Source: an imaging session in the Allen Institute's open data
# Same picture, different cells: eye position and running shape who responds in primary visual cortex

A mouse that knows eight pictures well watched them flash for an hour with nothing to earn. The screen repeated itself exactly, but the excitatory neurons of its primary visual cortex did not. In the picture-driven cells, about a fifth of the flash-to-flash variation followed two orderly influences.

The first was where the eye pointed. In cells sensitive to it, a shift of about four degrees halved the response to a favourite picture. Because this mouse held its eye further to one side when it ran, some cells that seemed inhibited by running were not inhibited at all. The second was running itself, which changed when the circuit fired. In the running mouse, cells mostly answered the picture's arrival. In the resting mouse, a separate group fired a sharp volley just after three of the pictures vanished. For those pictures, this afterword was the largest response the resting circuit made.

## The circuit and the experiment

Layer 2/3 of primary visual cortex receives visual signals from layer 4 and the thalamus and passes them to higher visual areas. Each excitatory cell there responds to particular patterns within a small patch of the retina, its receptive field. Local inhibition keeps most cells quiet, and inputs related to arousal and movement adjust how readily they fire.

This Allen Institute recording followed 451 distinct excitatory neurons, 175 µm deep, in a four-month-old male mouse. The cells made GCaMP6s, a protein that brightens when firing lets calcium in, and were imaged 31 times a second. "Activity" here means firing estimated from those brightenings, after removing the glow of the surrounding axons and dendrites, the neuropil.

The mouse had been trained to lick for water when a repeating picture changed, and had met these pictures in 29 earlier sessions. This was its first passive session with them, with the spout withdrawn. Pictures appeared for 250 ms, separated by 500 ms of grey. The picture changed 354 times, and 179 flashes were left out. Five minutes of grey came before and after, and a short film was then shown ten times. The head-fixed mouse ran steadily through 33% of flashes and was still through 39%.

All numbers describe this one session unless another study is named. Eye angles are estimated from the size of the eye in the video, so their scale is approximate.

## 1. A small cast carries the familiar pictures

Seventy-five cells, 17% of the population, responded both strongly and selectively to the pictures. These picture-driven cells produced half of all activity during the hour. Just 22 cells supplied half of the population's summed response to its favourite pictures. For 56 of the 75, only one picture evoked more than half the best response, and 69 kept the same favourite from the first half hour to the second.

One flash's activity identified the picture 99% of the time on held-out trials, against 12.5% by chance. The 75 cells alone reached 97%. The remaining cells reached 87%, so many weak preferences lie beneath the few strong ones, though some may be light spilling from neighbours.

Such sparseness is expected. In this task, familiar pictures recruit fewer and more selective excitatory cells than new ones (Garrett et al., 2020, eLife). Strong local inhibition probably lets only the best-matched cells fire.

## 2. A few degrees of eye position switch cells on and off

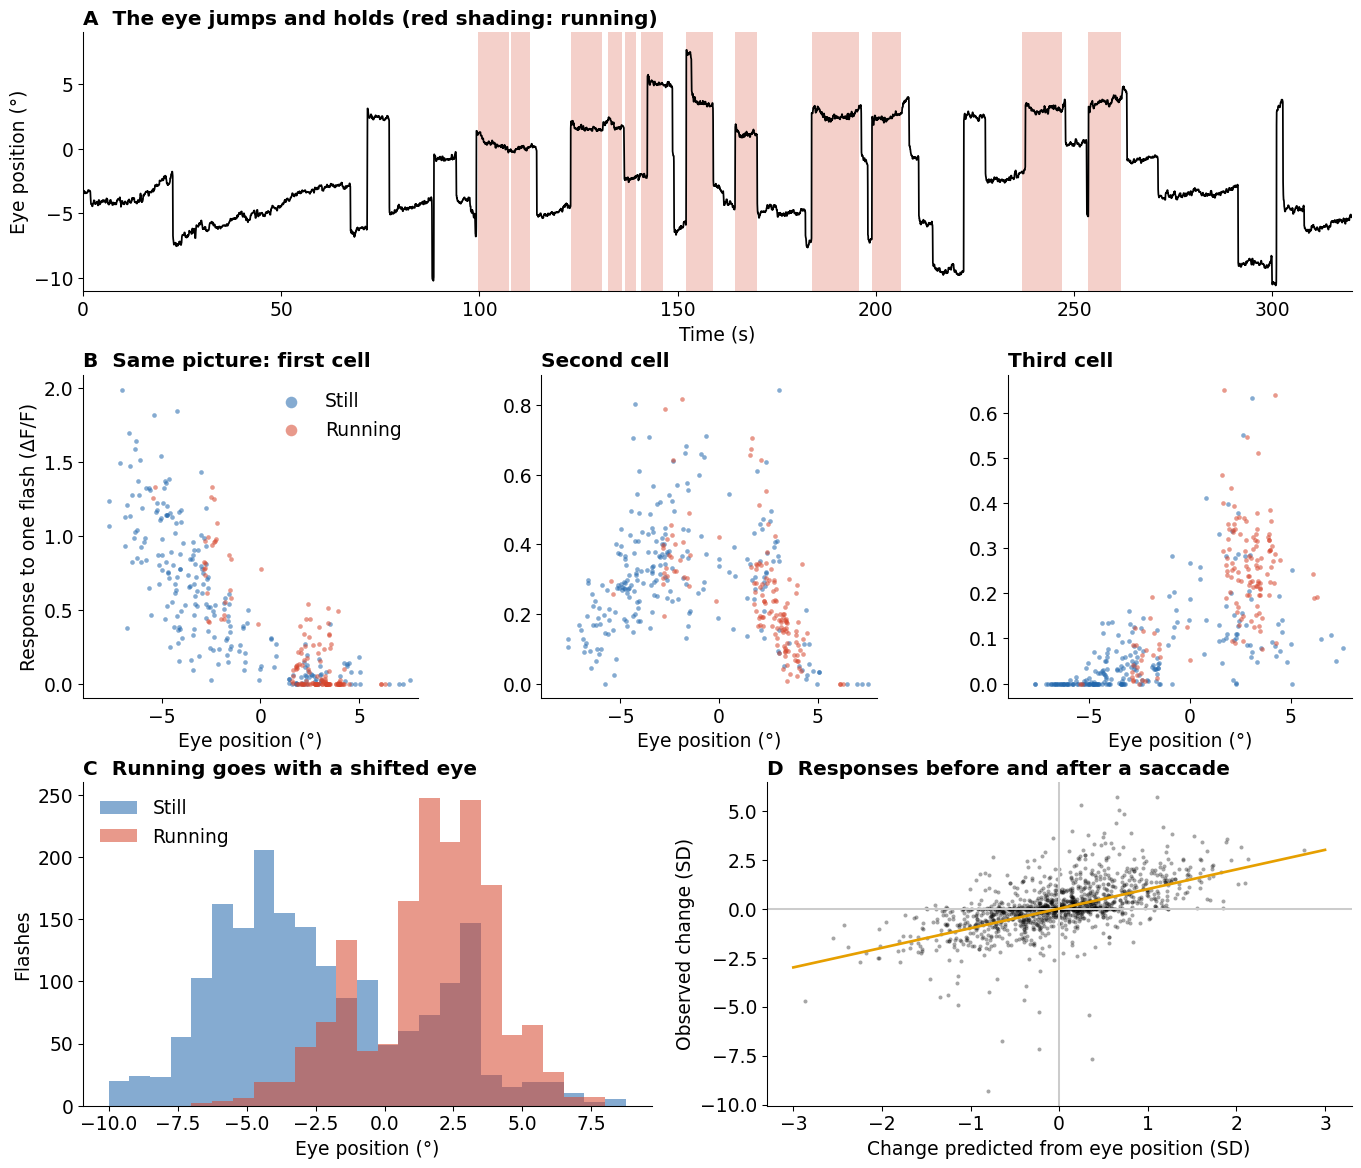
*A: five minutes of horizontal eye position. B: three strongly affected cells that prefer the same picture; each dot is one flash, and ΔF/F is fractional brightening. C: eye position in the two states. D: predicted and observed response changes across saccades, in standard deviations; the line marks equality.*

The eye made about eight saccades, or rapid jumps, per minute, and held its new position for seconds. The median jump was about 6°, close to the 6.65° mean of a large survey of head-fixed mice (King et al., 2023, eNeuro). Over the hour the eye ranged across roughly 12°.

Cells sharing a favourite picture wanted it in different places. Eye position mattered in 45 of the 75 cells beyond anything explained by running, pupil size, brain movement or time in the session. In eye-sensitive cells, the response averaged 46% of its best with the eye 3–5° from the best position, and 23% at 5–7°. Across all 75, eye position predicted an average 15% of the held-out flash-to-flash variance in response to the favourite picture, and up to 68% in single cells. Running predicted 7% and pupil size 2%, with the eye's lead clearest in the strongest cells. Eye position predicted almost nothing in the surrounding neuropil.

Saccades supplied a natural experiment. On 153 occasions the eye jumped between steady positions while one picture kept repeating. Responses changed by the amount expected from each cell's eye-position preference on other trials (correlation 0.57, slope 1.0). Where a large change was predicted, it went the right way 89% of the time. The result held for the 55 saccades with the mouse stationary before and after (correlation 0.56).

The likely mechanism is simple: the eye slides an edge or texture into or out of a receptive field. Receptive fields were not mapped, however, and that account may be incomplete, because eye position also mattered on the grey screen. Its effect there was about 17 times smaller, but the cells were also about 13 times less active. In proportion to their activity, one-third to two-thirds of the effect remained.

The effect on grey tended to point the same way as the effect during pictures (rank correlation across cells 0.54, or 0.25 by another measure of activity). Of 27 cells with a second effective picture, 20 favoured the same side for both. Sliding unrelated pictures across the retina need not produce such agreement. Cortex may also receive a signal about eye position or posture. Saccades in head-fixed mice accompany attempted head turns (Meyer et al., 2020, Current Biology), and the pulvinar, a thalamic nucleus, sends saccade signals to this area (Miura and Scanziani, 2022, Nature). Fixed features such as the screen's edge are another possible cause.

## 3. The population keeps much of the picture's identity through these shifts

Single cells were fragile, but the population was less so. A linear readout trained with the eye on one side named the picture 98–99% of the time on that side. With the eye about 7° away it still scored 78–79%. Within stillness alone, and with fewer training trials, the drop was from 93% to 61–64%. Switching between running and stillness with the eye on the same side left accuracy at 89–96%. Moving the eye therefore disturbed the code more than changing state did.

The cells also reported where the eye was. Given the picture, one flash's activity located the eye with a median error of 1.1°, against 2.9° for a fixed guess.

This shaped what would ordinarily be called correlated noise. Take pairs of strongly eye-sensitive cells with the same favourite picture. Those favouring the same side fluctuated together (correlation 0.41, 43 pairs), and those favouring opposite sides fluctuated in opposition (−0.23, 47 pairs). With eye position accounted for, the values became 0.25 and 0.01. Cells that appeared to compete were taking turns as the eye moved. Their staggered, overlapping preferences probably explain the population's tolerance: a downstream neuron pooling several would keep responding as the eye wandered.

## 4. Running strengthens responses to the picture and suppresses responses to its end

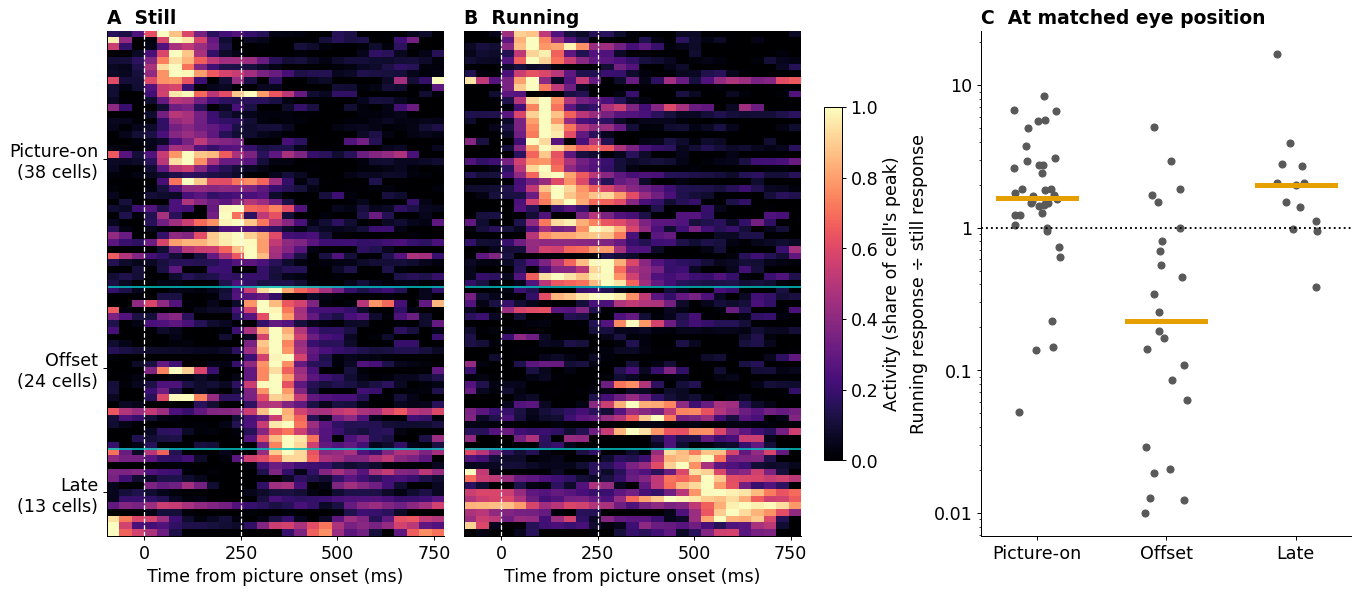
*A, B: each row is one cell's response to its favourite picture, in the same order and on the same scale in both states. Dashed lines mark the picture's start and end. C: the effect of running at matched eye position; bars are medians.*

The picture-driven cells fired in a stable order, with peak times agreeing between independent halves of the trials (rank correlation 0.94). They can be divided by timing into three groups. Thirty-eight picture-on cells peaked during the flash or just as it ended, 25 of them at around 110 ms. Twenty-four offset cells peaked in a tight cluster around 340 ms, about 90 ms after the picture vanished. Thirteen late cells peaked in the grey gap, between 440 and 690 ms.

The eye sat about 5° further to one side during running, so the effect of running has to be judged at equal eye positions. The first cell in the eye-position figure shows why. Its response during running was 0.4 times its resting response, which looks like inhibition. At the same eye position, it was 1.5 times the resting response. Of 25 cells apparently suppressed by running, 17 remained significantly so, and 13 of those were offset cells.

At matched eye position, running multiplied the median response of picture-on cells by 1.6 and of late cells by about 2. It cut the median offset cell's response to 0.22 of its resting size. The split held when timing and running effects were measured on separate trials, and when time in the session was matched too. Fifteen offset cells preferred the same picture, but the other nine were typically suppressed too. Among cells preferring one other picture, running enhanced all eight picture-on cells and suppressed all four offset cells.

The rule had exceptions: four picture-on cells were significantly suppressed and three offset cells enhanced. The late cells' gain was also less secure, falling to 1.1 by another measure of activity.

Running is known to raise visual responses and weaken suppression from the surrounding scene (Ayaz et al., 2013, Current Biology), which could account for the picture-on cells. A uniform rise in gain cannot account for the offset cells. Averaged over the whole flash cycle and all cells, activity was nearly the same in the two states. Running mainly changed which cells fired, and when.

## 5. The offset volley builds up over many seconds of rest

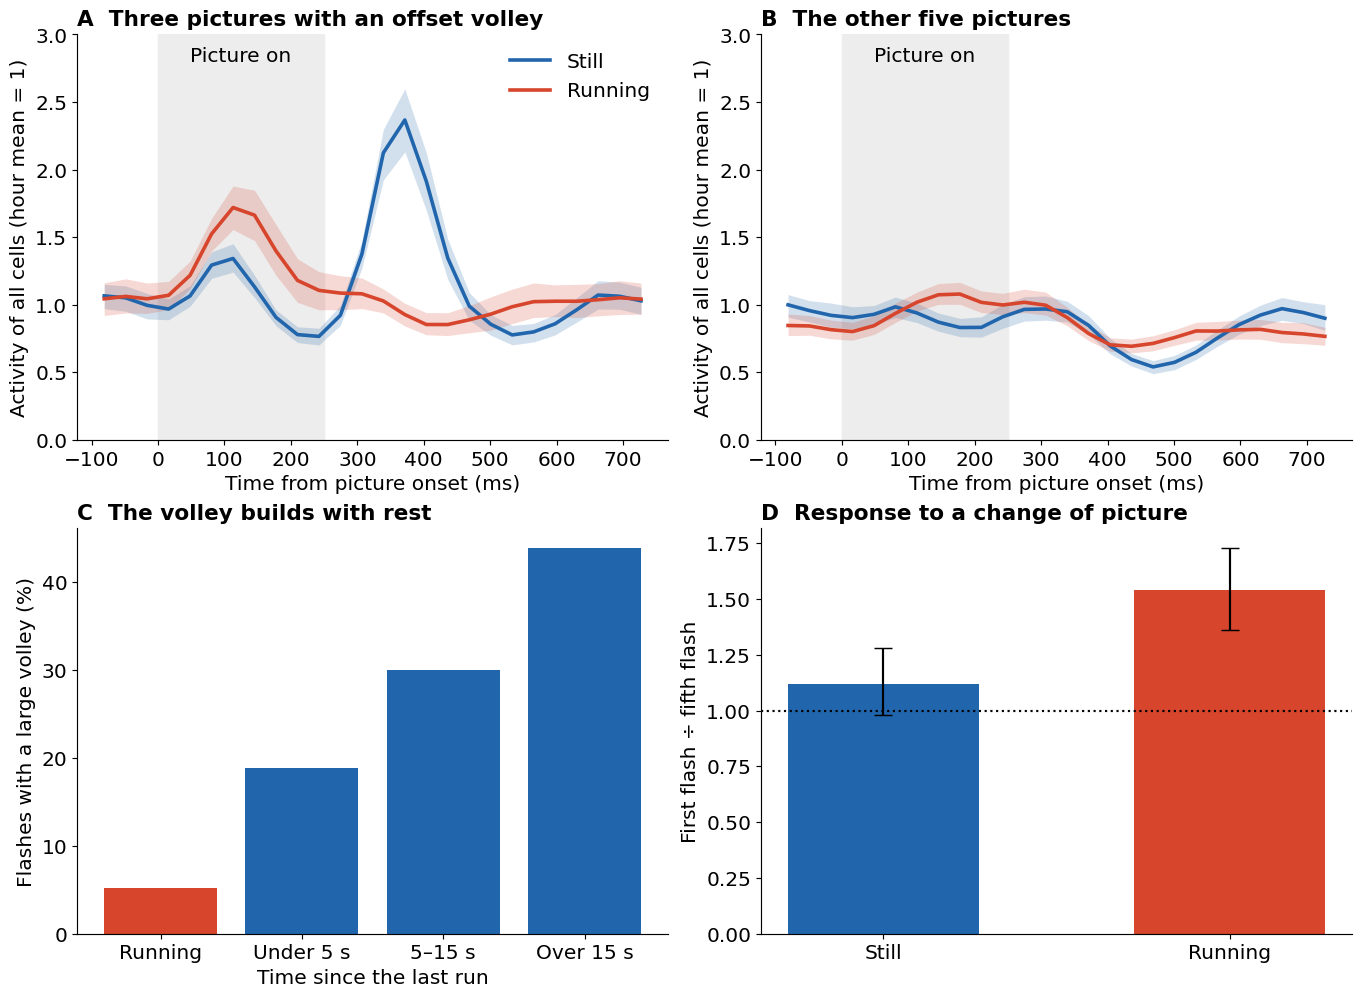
*A, B: mean activity of all 451 cells. C: how often the volley exceeded a size reached on only 5% of running flashes. D: the first flash of a changed picture relative to its fifth. Bands and error bars are 95% intervals.*

Three of the eight pictures produced a population-wide offset volley, and 20 of the 24 offset cells preferred one or another of them. In the still mouse these pictures raised population activity to 1.3 times its hourly mean. Activity then dipped below the mean and, at about 370 ms, surged to 2.4 times the mean. During running the first peak grew to 1.7 and the surge disappeared. At matched eye position, running halved activity in the offset window (ratio 0.49, 95% interval 0.41–0.61).

The other five pictures produced no volley. In the still mouse they scarcely raised total activity on average, despite driving their own few cells, and were followed by a dip to about half the mean.

The volley did not return in full as soon as the mouse stopped. Large volleys followed 19% of flashes in the first five seconds after a run, 30% over the next ten seconds, and 44% after longer rest. Across 80 resting stretches of these pictures, volley size tracked time since running (rank correlation 0.50) but not pupil size (−0.11). The volley also appeared in the neuropil. It was not a movement artefact, since average brain displacement in the imaging plane over the flash cycle was under 0.1 µm.

A plausible mechanism is rebound from inhibition. Thalamic relay cells fire bursts after being hyperpolarised for 100 ms or more, and an active state shifts them towards steady firing (Spacek et al., 2022, eLife). A picture that suppresses one set of relay cells could release a synchronous burst when it ends, more readily as the thalamus settles into rest. That would explain the volley's sharp timing, picture specificity and slow return. It remains a guess, because the thalamus was not recorded.

There is a rival. Familiar stimuli can set off oscillations near 5 Hz in this area (Gao et al., 2021, Journal of Neuroscience). The two resting peaks here were about 260 ms apart, and a faint third followed about 290 ms later, as a rhythm near 4 Hz would predict. With only one flash duration, a response to the picture's end cannot be separated from the second beat of a rhythm started by its arrival.

## 6. A change of picture stands out mainly during running

No change was rewarded, yet the first flash of a changed picture evoked more activity than its fifth. With the eye in the same place for both, the ratio was 1.54 during running (interval 1.36–1.73, 60 changes). In stillness it was only 1.12 (0.98–1.28, 85 changes). The size of this advantage depended on how firing was estimated, but it was larger during running by every measure tried. Adaptation of recently used inputs is the simplest explanation, with the running circuit perhaps more able to amplify fresh input.

Missing flashes produced no general alarm. Total activity during an omission was 0.98 times that of the preceding flash cycle: 0.86 during running and 1.12 in stillness. Only a few per cent of cells became more active, and most that became less active were picture-driven. Late cells kept a median 84% of their usual activity when their favourite picture was omitted, whereas picture-on and offset cells kept 13% and 16%. Late cells were much quieter during omissions of other pictures. Their firing therefore looks like a lingering after-effect of a particular picture, and need not imply prediction.

## 7. Grey screen and film bring out different cells

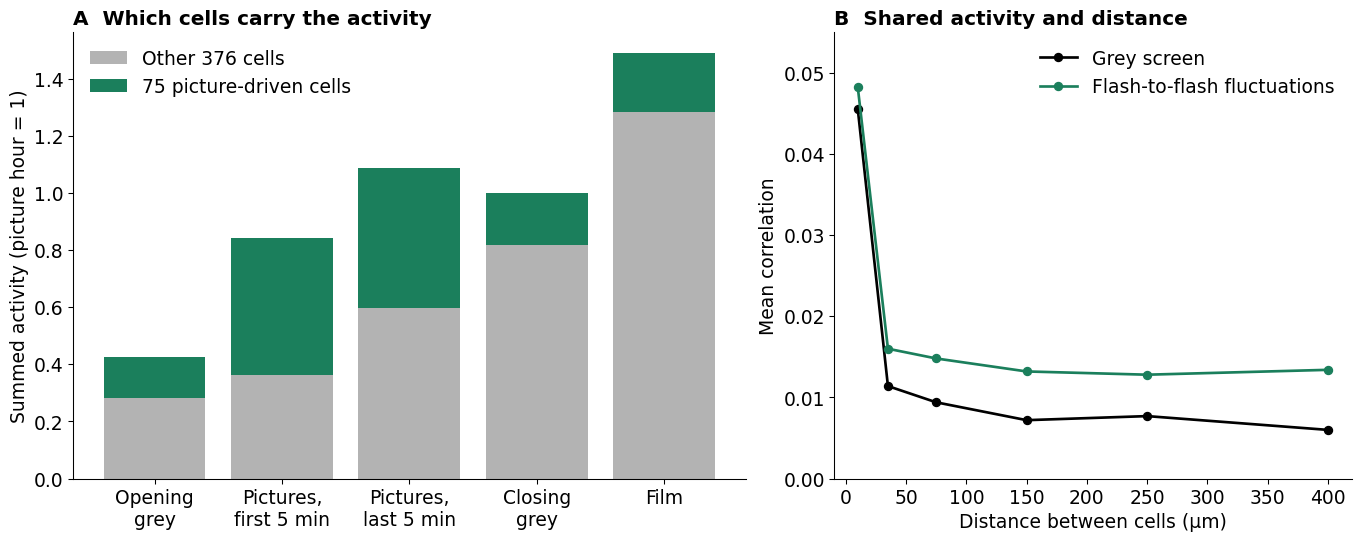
*A: summed activity in five parts of the session. B: mean correlation between pairs of cells against their separation.*

The circuit was as active during the closing grey screen as during the average minute of pictures, but different cells were responsible. The picture-driven cells' share fell from 50% to 18%; on the opening grey it had been a third. The other cells became 37% more active than in the last five minutes of flashes. They had not grown quieter when the flashes began, however, so this need not mean that pictures hold them down. It may be an after-effect of the hour's stimulation.

The opening grey screen held only 43% as much activity as the closing one. The mouse ran far more during it, but the gap remained within each state. Background activity climbed for the first 20 minutes of pictures and then levelled off. A slow change of state is possible, but so is settling of the focal plane, because the tissue drifted most early on.

Ten minutes of grey revealed little trace of the picture code. Cells with the same favourite picture were barely more correlated than cells with different favourites (0.012 against 0.008, not significant). A marginal difference emerged once behaviour and the shared background were removed. Across all pairs, correlations on grey resembled flash-to-flash correlations only weakly (0.11), but two halves of the grey period agreed little better (0.17), so a real likeness could be hidden. Saccades on grey were followed by a brief 1.4- to 2-fold rise in activity, though some coincided with the start of a run.

The film evoked 1.5 times the activity of the pictures and drove 56 cells reliably across repeats. Only seven belonged to the picture-driven group, where chance predicts nine. Many cells that were quiet for an hour were evidently able to respond, given the right stimulus.

Location said little about function. Picture-driven cells 20–100 µm apart shared a favourite 15% of the time, the same as more distant pairs. Correlations on grey declined only from 0.011 at 20–50 µm to 0.006 beyond 300 µm. The higher value for touching cells, about 0.05, may be shared light. This fits the intermingled arrangement of preferences known in mouse visual cortex.

## What one session can show

These results come from one field in one mouse, and running and eye movements were the animal's own choices. Calcium imaging misses isolated spikes. The neuropil correction also matters for small correlations: a weaker one leaves pairs correlated at about 0.2, and the stronger one used here may remove some real shared firing. Without unfamiliar flashed pictures or a rewarded period for comparison, none of the effects can be credited to learning or to passivity.

Within those limits, this layer largely preserved the identity of a familiar picture while its active membership kept changing. Eye position selected among the cells tuned to that picture. For three of the eight pictures, the stronger response followed their arrival during running and their disappearance during rest.

